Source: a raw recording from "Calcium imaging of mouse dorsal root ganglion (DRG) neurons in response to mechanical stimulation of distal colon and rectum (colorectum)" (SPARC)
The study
The authors image sensory neurons in mouse dorsal root ganglia (DRGs) still connected ex vivo to the distal colon and rectum, to characterise how colorectal afferents respond to mechanical and chemical stimuli and where their cell bodies lie.

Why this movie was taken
It is one of many recordings covering ganglia from several spinal levels. This is the L1 DRG of a female mouse, 29.7 weeks, saline group. VGLUT2 neurons express GCaMP6f (brighter when calcium rises); widefield. The stimulus, inferred from the file name, is probably graded colorectal distension (steps from 15 to 60 mmHg); onset times are not recorded. Top panel: fluorescence as deposited, reduced in size. Bottom panel: same field, aligned, each spot's rise over its baseline relative to its surroundings (black none, white 4%), lightly smoothed in space and time. It hides field-wide changes and can light up with focus shifts, movement or debris; rings or crescents are probably dust. 175 frames, 0 to about 35 s (timed from this mouse's other recordings), one in 12 of 2100 kept, so brief events may be missed. Scale unknown. Only a small share of a ganglion's neurons serve the colon; the recording was not chosen for its content and may be uneventful.

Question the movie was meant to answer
Do any neurons in this ganglion change their calcium signal during the recording, and if so where and when?

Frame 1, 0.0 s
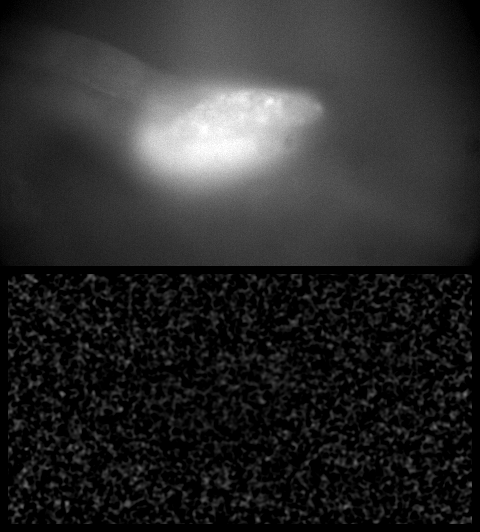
This L1 dorsal root ganglion holds the cell bodies of sensory neurons, each with a single axon that splits, one branch running to a peripheral target and the other to the spinal cord. In mice, the afferents from L1 that serve the colon travel mainly in the lumbar splanchnic nerves, and only a minority of the ganglion's neurons belong to them. Stretch of the gut wall opens mechanosensitive channels in their endings. The resulting spikes travel to the ganglion and invade the cell body, where voltage-gated calcium channels open and GCaMP6f brightens. The probable graded distension therefore asks which cell bodies are recruited, at what pressure, and whether they adapt or keep firing.

For now the VGLUT2 neurons appear to be at rest. The ganglion glows from baseline GCaMP6f, far brighter than the nerve or root joining its broad end, as expected where cell bodies are packed together. A few brighter somata stand out along one edge and toward the tapered end, but this may reflect higher expression or better focus rather than activity; elsewhere out-of-focus light merges the cells. The map of rises shows only fine speckle, no stronger over the ganglion than outside it, so no neuron is detectably above its baseline.

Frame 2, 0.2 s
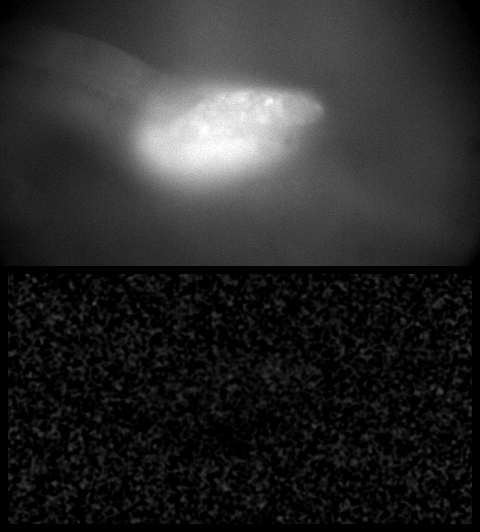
The VGLUT2 neurons still show no resolved calcium response. The brighter somata along the edge and toward the tapered end keep their places, relative brightness and sharpness, and no cell-sized spot rises in the map. The speckle weakens across the whole field, including outside the ganglion, so it reflects noise, probably lighter smoothing of the very first map, rather than neurons falling silent.

A very faint, diffuse haze lies over the tapered half of the ganglion, but it has no cell outline and barely exceeds the speckle. With no change in sharpness it gives no sign of a focus shift. It means only that this region is slightly brighter than its usual level, which shared weak activity, expression-rich tissue before bleaching or a small position change could each produce, and I would not call it recruitment. A fifth of a second is enough for GCaMP6f to begin reporting a strong burst, but too short to show that these cells are unresponsive, especially as the onset of distension is unknown.

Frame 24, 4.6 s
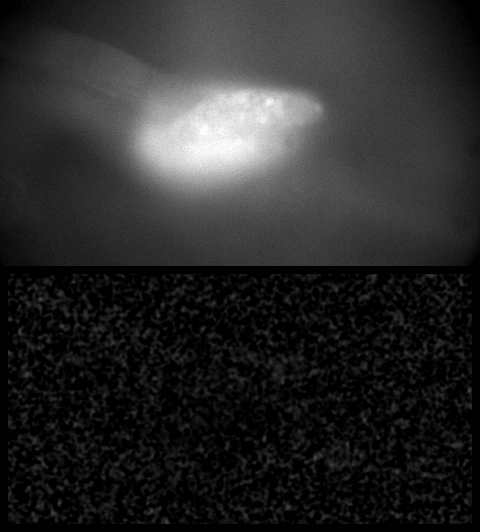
The VGLUT2 neurons remain near baseline over these four and a half seconds, with no soma showing a resolved calcium rise. A burst strong enough to load a cell body with calcium should brighten GCaMP6f within a few tenths of a second, and in other mouse ganglia the signal returns to baseline within 1 to 2 s (PMC6513768), leaving a compact, cell-sized spot in the meantime. None appears, and the bright somata along the edge and toward the tapered end keep their relative brightness.

The faint haze over the tapered half persists at a nearly constant level without gaining a cell outline. Bursts in many cells should rise and fall, so its steadiness argues for a slightly high starting brightness of this tissue rather than shared firing, though I cannot exclude weak, constant activity. A small streak appears around 3 to 4 s, dims briefly and is faintly back by 4.6 s, but it lies outside the ganglion, beyond the packed cell bodies, so it is probably debris or movement.

Either distension has not begun, or any colonic afferents in view are below threshold or firing too sparsely to detect.

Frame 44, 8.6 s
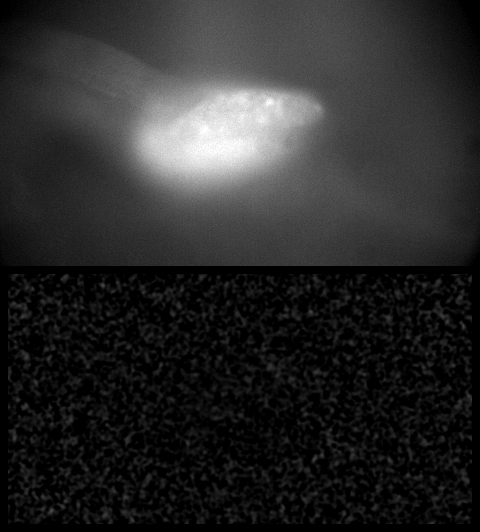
The VGLUT2 neurons still show no resolved calcium response about nine seconds in. The faint haze over the tapered half of the ganglion declines gradually from about 5 s and is still weakly present at 8.6 s, without ever outlining a soma. The somata keep their sharpness through this decline, so a focus change does not explain it. A slow, smooth loss over a whole region suits bleaching of bright tissue or settling of the preparation better than neurons ceasing to fire together, although a slowly falling resting calcium would look similar. The ganglion also sits slightly displaced from about 5 s onward, by much less than a cell width.

The streak beyond the ganglion returns, strongest around 5.2 and 6.4 s and fainter near 7 and 8 s, in nearly the same place. Recurrence makes a single passing particle less likely; tissue or a fibre rocking, perhaps with bath flow, is my guess. It lies away from the packed cell bodies, so it is not evidence of a firing soma.

No recruitment is detectable, but weak firing, or activity in blurred, deeper cells, could still be missed.

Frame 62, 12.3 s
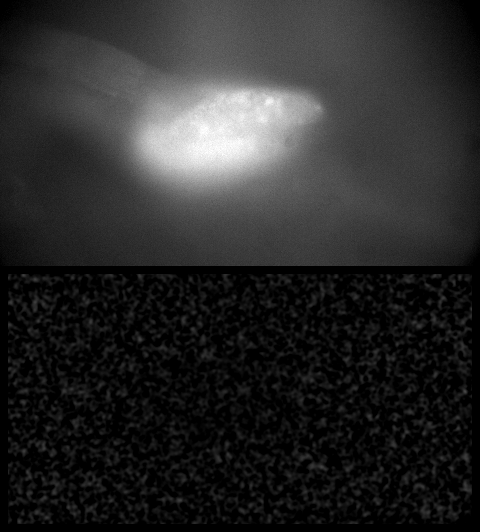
The VGLUT2 neurons stay quiet through 12.3 s: no soma brightens over its baseline, and the brighter cells along the edge and toward the tapered end keep their relative intensities. The faint haze over the tapered half no longer stands out from the speckle, so it offers no support for a slowly building shared response.

In other work, tonic, slowly adapting colonic afferents fire throughout a distension step. Calcium entering with each spike should then accumulate in the cell body and hold GCaMP6f up for seconds, and no such plateau appears in the resolved somata. If the colon is already distended, any of its afferents among these cells are probably below threshold or firing too sparsely to detect; equally, the step may not have begun.

The streak beyond the ganglion returns, clearest at 11.1 s, and is nearly gone by 12.3 s. Its repetition away from the packed somata still fits small tissue or fibre movements better than neuronal firing.

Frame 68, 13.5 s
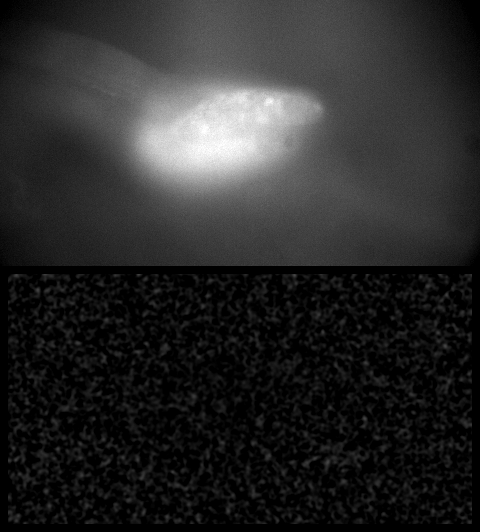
The VGLUT2 neurons show no resolved calcium response over this further 1.2 s: no soma rises above its baseline, and the haze over the tapered half does not return. The speckle is, if anything, weaker over the bright ganglion than in the dim surroundings, as expected where more light reduces relative noise. A compact rise of a percent or two lasting about a second in a sharp soma should therefore have been visible. That matters because in other mouse ganglia a single action potential usually brightens the cell body by more than 3% (PMC6513768), though out-of-focus light here would dilute such a signal and blurred, deeper cells remain poorly tested.

The somata and the thin line in the attached nerve or root show no measurable change in sharpness since 12.3 s, so neither a tilt nor a loss of calcium needs explaining. The streak beyond the ganglion is only faint, around 13.3 to 13.5 s, and still gives no evidence of a firing cell body.

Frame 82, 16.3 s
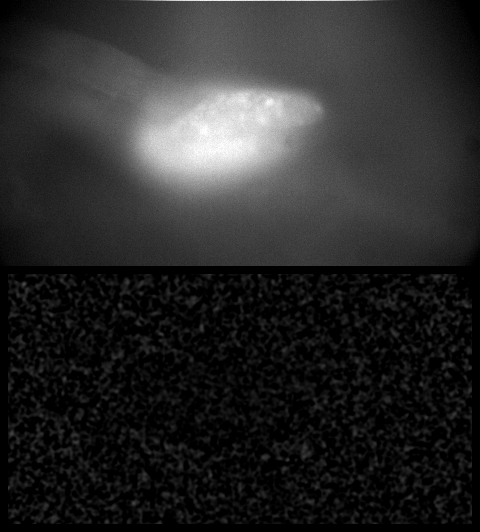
The VGLUT2 neurons still show no resolved calcium response: through 16.3 s no cell-sized rise appears over the ganglion, and the brighter somata keep their places and relative brightness. At nearly 3 s, this interval is long enough to show sustained firing as a lasting GCaMP6f rise in a sharp cell body, so strong tonic activity is unlikely in those cells. A few isolated spikes could still be lost in the speckle.

The somata near the tapered end and the thin line in the attached nerve or root both look softer than at 13.5 s, just as the whole ganglion is displaced by a small fraction of a cell. Because cell bodies and fibres blur together with that movement, a position or focus change is likelier than falling calcium. The faint patch beyond the ganglion keeps flickering and changing shape, as moving tissue or debris would. The silence cannot tell an undistended colon from afferents below threshold.

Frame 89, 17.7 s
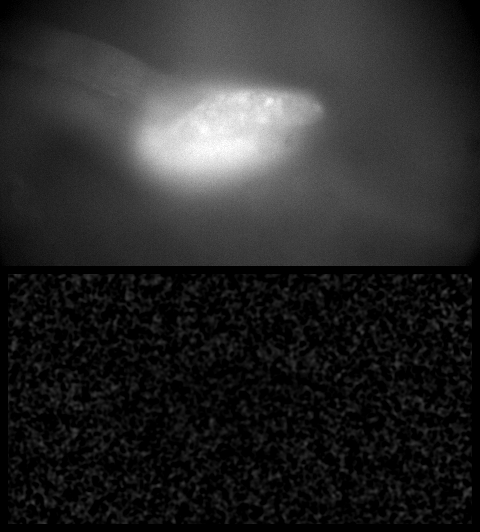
The VGLUT2 neurons show no resolved calcium response over this further 1.4 s: no soma rises above its baseline, and the bright cells keep their relative intensities. A burst starting early in this interval should still be visible, since GCaMP6f rises within tenths of a second and a loaded cell body clears calcium more slowly. Strong recruitment of the sharp somata is therefore unlikely here, but single spikes and blurred, deeper cells remain untested.

The somata near the tapered end and the thin line in the attached nerve or root look crisper again, reversing the softening seen at 16.3 s. At most a trace of the earlier haze returns over the tapered half by 17.7 s, without a cell outline. Sharpness and haze returning together supports the tissue drifting in and out of focus, perhaps with bath flow or gut movement, over shared activity. The streak beyond the ganglion reappears around 16.7 to 16.9 s and is lost in the speckle by 17.7 s, consistent with such movement.

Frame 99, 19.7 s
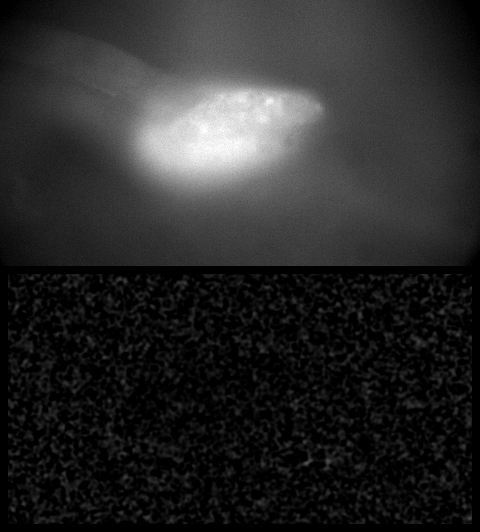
The VGLUT2 neurons still show no resolved calcium response through 19.7 s, and the bright somata keep their relative intensities. A faint smudge appears near the bright cells along the edge at 18.7 s, but it has no cell outline, is matched by another well outside the ganglion, and is gone by 19.1 s. A burst-loaded cell body should clear calcium more slowly than that, so I would not count it as a transient.

The streak beyond the ganglion is faintly present at 18.1 to 18.3 s, lost at 18.7 s, and returns to be clearest at 19.7 s. The somata show no measurable change in sharpness meanwhile and the line in the attached nerve or root does not sharpen, so the streak can come and go without a focus change in the ganglion and more probably reflects local movement where it lies. The haze over the tapered half does not return. Sparse or deep firing remains untested.

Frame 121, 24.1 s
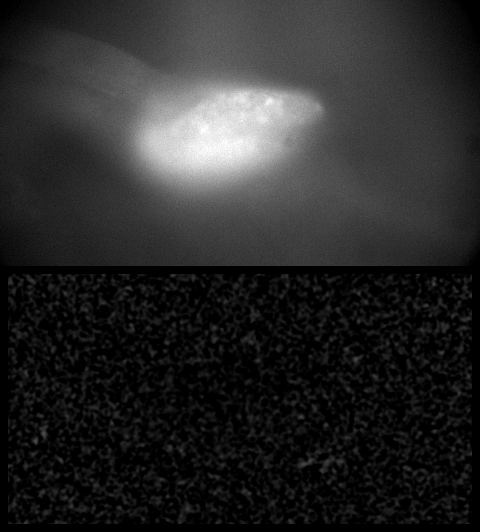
The VGLUT2 neurons still show no resolved calcium response across this longer, 4.4 s interval: no cell-sized rise appears over the ganglion, and the brighter somata keep their relative intensities. This stretch is long enough for a tonically firing afferent to build up calcium, so sustained strong firing in the sharp somata is unlikely. A brief, rapidly adapting burst, or activity in the blurred, deeper cells, could still escape.

The streak beyond the ganglion is mostly lost from about 20.5 to 22.9 s, then returns at 23.1 s and persists, more spread out, at 24.1 s. The somata and the line in the attached nerve or root keep the sharpness they had at 19.7 s, so the streak again does not follow the ganglion's focus. Local movement remains likeliest; intermittent calcium signals in a fibre are possible but unsupported by any responding cell body.

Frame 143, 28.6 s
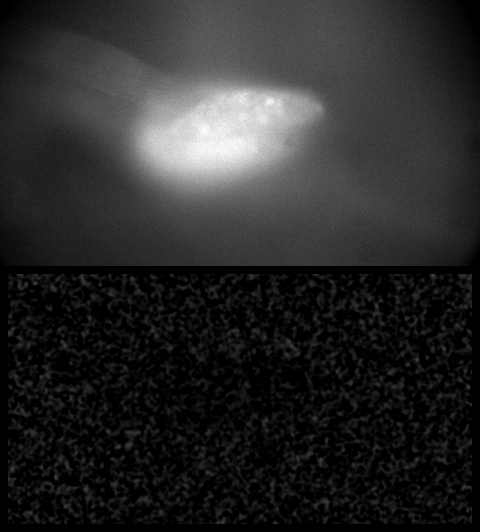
One L1 neuron may be starting to raise its calcium at the very end of this 4.5 s interval. At the ganglion's edge, beside the bright somata, a diffuse brightening builds from about 28.2 s to roughly half a percent at 28.6 s. This exceeds the usual fluctuation at that spot, and neighbouring stretches of the margin do not share it. It still lies almost within the speckle and has no clear outline. A first few spikes in a soma just out of focus could cause it, but so could a small shift of this steep, bright margin. Elsewhere the VGLUT2 neurons stay at baseline.

A separate faint smudge at the margin near the tapered end at 28.6 s has no cell outline and does not exceed its normal fluctuation, so I would not count it.

The streak beyond the ganglion vanishes near 24.5 s, returns strongly around 25.1 to 25.3 s, is lost near 26 s and reappears at 27.0 to 27.8 s, as recurrent local movement would. The line in the attached nerve or root is softer at 28.6 s than at 24.1 s while the somata are unchanged, so any focus change is small.

Sustained strong firing in the other sharp somata remains unlikely, but this still cannot separate subthreshold afferents from an undistended colon.

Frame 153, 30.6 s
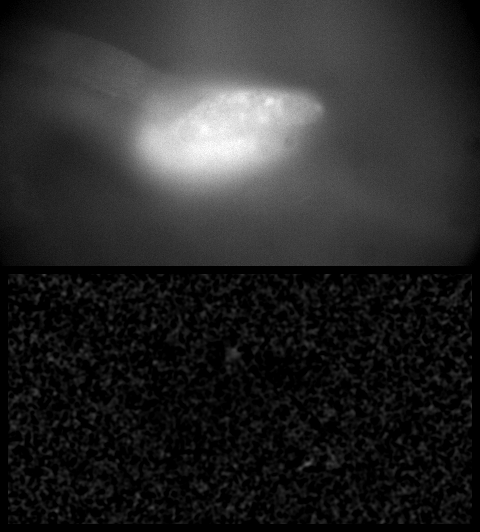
One L1 neuron is now probably raising its calcium, the first credible response in this recording. The brightening at the ganglion's edge, beside the bright somata, grows steadily from about half a percent at 28.6 s to about 1.2% by 30.0 s and holds there at 30.6 s, sharpening into a roughly cell-sized spot. A ramp of nearly two seconds is slower than a single burst would give; it suits spikes arriving repeatedly, so that each adds calcium before the last is cleared. In other mouse ganglia GCaMP6f transients begin to sum above 0.5 spikes per second (PMC6513768). The rise is small, perhaps because the cell is out of focus and other light dilutes it.

Movement remains an alternative, because the spot sits on a steep, bright margin that shifts slightly over these seconds and the streak beyond the ganglion returns at 29.2 s and from 30.0 s. But equal or larger shifts earlier lit no such spot, neighbouring margin does not brighten, and the somata are no crisper. The smudge at the tapered end's margin did not grow, so it was not recruitment. Without a known onset, neither a distension response nor colonic identity can be assigned.

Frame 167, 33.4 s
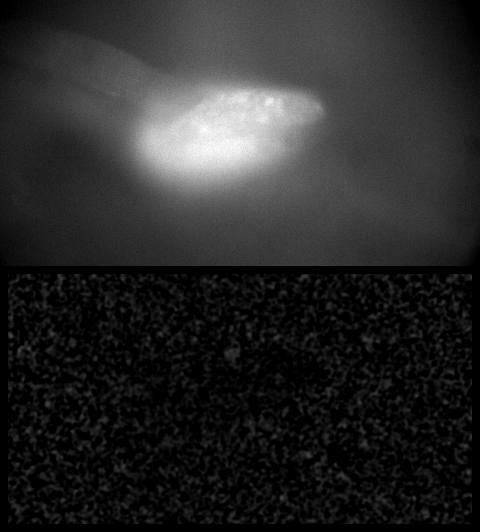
The candidate neuron at the ganglion's edge keeps its calcium raised throughout these 2.8 s, on an uneven plateau rather than a decaying transient. Its compact rise stays in one place, holds at about 1.2 to 1.4% from 30.6 to 32.8 s, highest near 32.0 s, and eases to about 1.0% by 33.4 s. Because GCaMP6f in these cell bodies normally falls back within 1 to 2 s of the last spikes (PMC6513768), a plateau of about three seconds implies that firing continued, or that this cell clears calcium unusually slowly; the easing would then mean slower firing.

The streak beyond the ganglion is gone from 31.2 to about 33.2 s while the rise is at its strongest, and the somata keep the sharpness they had at 30.6 s. Both weaken the focus explanation and favour calcium, although a lasting small shift of this steep bright margin could still contribute. No other soma joins it, so any recruitment is sparse. Its colonic identity, and any link to distension, remain unknown.

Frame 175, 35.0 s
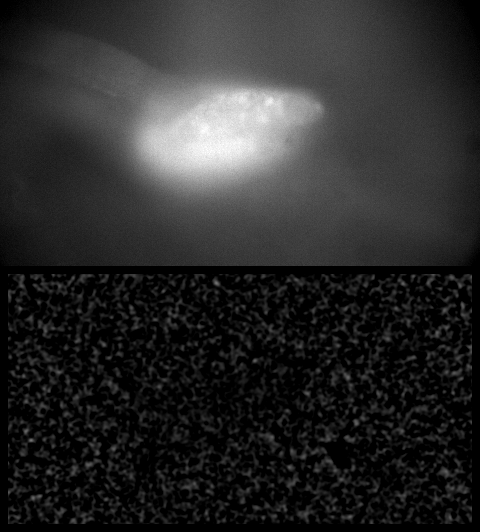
The candidate neuron at the ganglion's edge is still above baseline when the recording ends. Its rise stays near 1.0 to 1.1% until 33.8 s, climbs again to about 1.25% at 34.0 to 34.4 s, then declines to about 0.8% by 35.0 s, as the spot becomes fainter and more diffuse. In the map it sinks toward the speckle, which is stronger in the last frame, but its fluorescence has not returned to its earlier level. A rebound followed by a partial fall within half a second suits renewed spiking and then calcium clearance. The streak beyond the ganglion returns around 33.6 to 34.4 s and goes as the rise falls, so some contribution from movement cannot be excluded; nearby margin, however, does not brighten with it.

A second, smaller spot appears beside the bright somata at 34.4 to 34.8 s, under one percent. It comes too close to the end to tell a transient from noise.

The recording therefore ends with one probable but unconfirmed responder, from about 28.2 s to beyond 35 s, and no other sustained response. Sparse or deep firing, and any link to distension, remain untested.

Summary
Sensory neurons in the L1 ganglion carry signals from peripheral endings to the spinal cord. Gut stretch opens mechanosensitive channels in colonic endings, and spikes that invade the cell body admit calcium, brightening GCaMP6f. Nearly all resolved VGLUT2 neurons stayed at baseline for 35 s. A faint haze over the tapered half faded gradually over the first 12 s or so without outlining a soma and without a matching focus change, so it was probably bleaching or settling rather than firing.

One compact rise then appeared at the ganglion's edge, beside the bright somata. It began at about 28.2 s, ramped to about 1.2% by 30.0 s, held at 1.2 to 1.4% until 32.8 s, eased to 1.0%, rebounded to 1.25% at 34.0 to 34.4 s and was still about 0.8% above baseline at 35.0 s. Neighbouring margin stayed flat, and earlier tissue shifts as large or larger produced no such spot. Repeated or sustained spiking in one soma is the likeliest cause. A streak beyond the ganglion came and went throughout, probably from local movement. Strong tonic firing in the other sharp somata is unlikely; sparse or deep firing is untested.

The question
Yes, probably one neuron changed its calcium: a soma at the ganglion's edge beside the bright somata, from about 28.2 s until the recording ended; the frames at 30.0 to 32.4 s show it best. Its small size and steep bright margin leave it short of proof. However, in another recording of the same ganglion at a different layer, a compact rise occupies nearly the same place, raised at the start and falling over about 8 s with two rebounds. A place active in both recordings, and silent in another mouse's L1 ganglion, argues against chance noise or a fixed camera fault. No other resolved soma gave a sustained response; a second small spot at 34.4 to 34.8 s came too late to judge. Blurred, deeper cells and brief events between kept frames could be missed. Without a stimulus trace, the silence cannot separate an undistended colon from subthreshold afferents, and the candidate cannot be called colonic.

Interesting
1. The candidate ramped for nearly two seconds, stayed up for at least five more and rebounded. GCaMP6f in mouse ganglion somata usually returns to baseline within 1 to 2 s, and spikes sum above 0.5 per second (PMC6513768), so continued firing is the simplest reading (moderate confidence). Distension steps in that earlier study lasted 5 s, similar to this response, but its appearance in both recordings could also mean spontaneous firing. All 2100 frames, with motion-corrected traces from the candidate and neighbouring margin, would show whether single fast transients ride on the plateau; repeated timed distensions would test its link to the colon.

2. A streak outside the packed somata recurred in nearly the same place, without following the ganglion's focus. Movement of tissue or a fibre is likeliest (moderate confidence); calcium in an axon is possible but unsupported. Stopping bath flow, imaging a calcium-insensitive marker and blocking spikes with lidocaine would separate these.

3. Some somata stayed brighter than their neighbours for the whole recording. Stable differences probably reflect expression, focus or cell type, rather than steady firing (moderate confidence, as sustained high calcium would look the same). Confocal imaging with a reference fluorophore, followed by staining for neuronal subtypes, would test this.

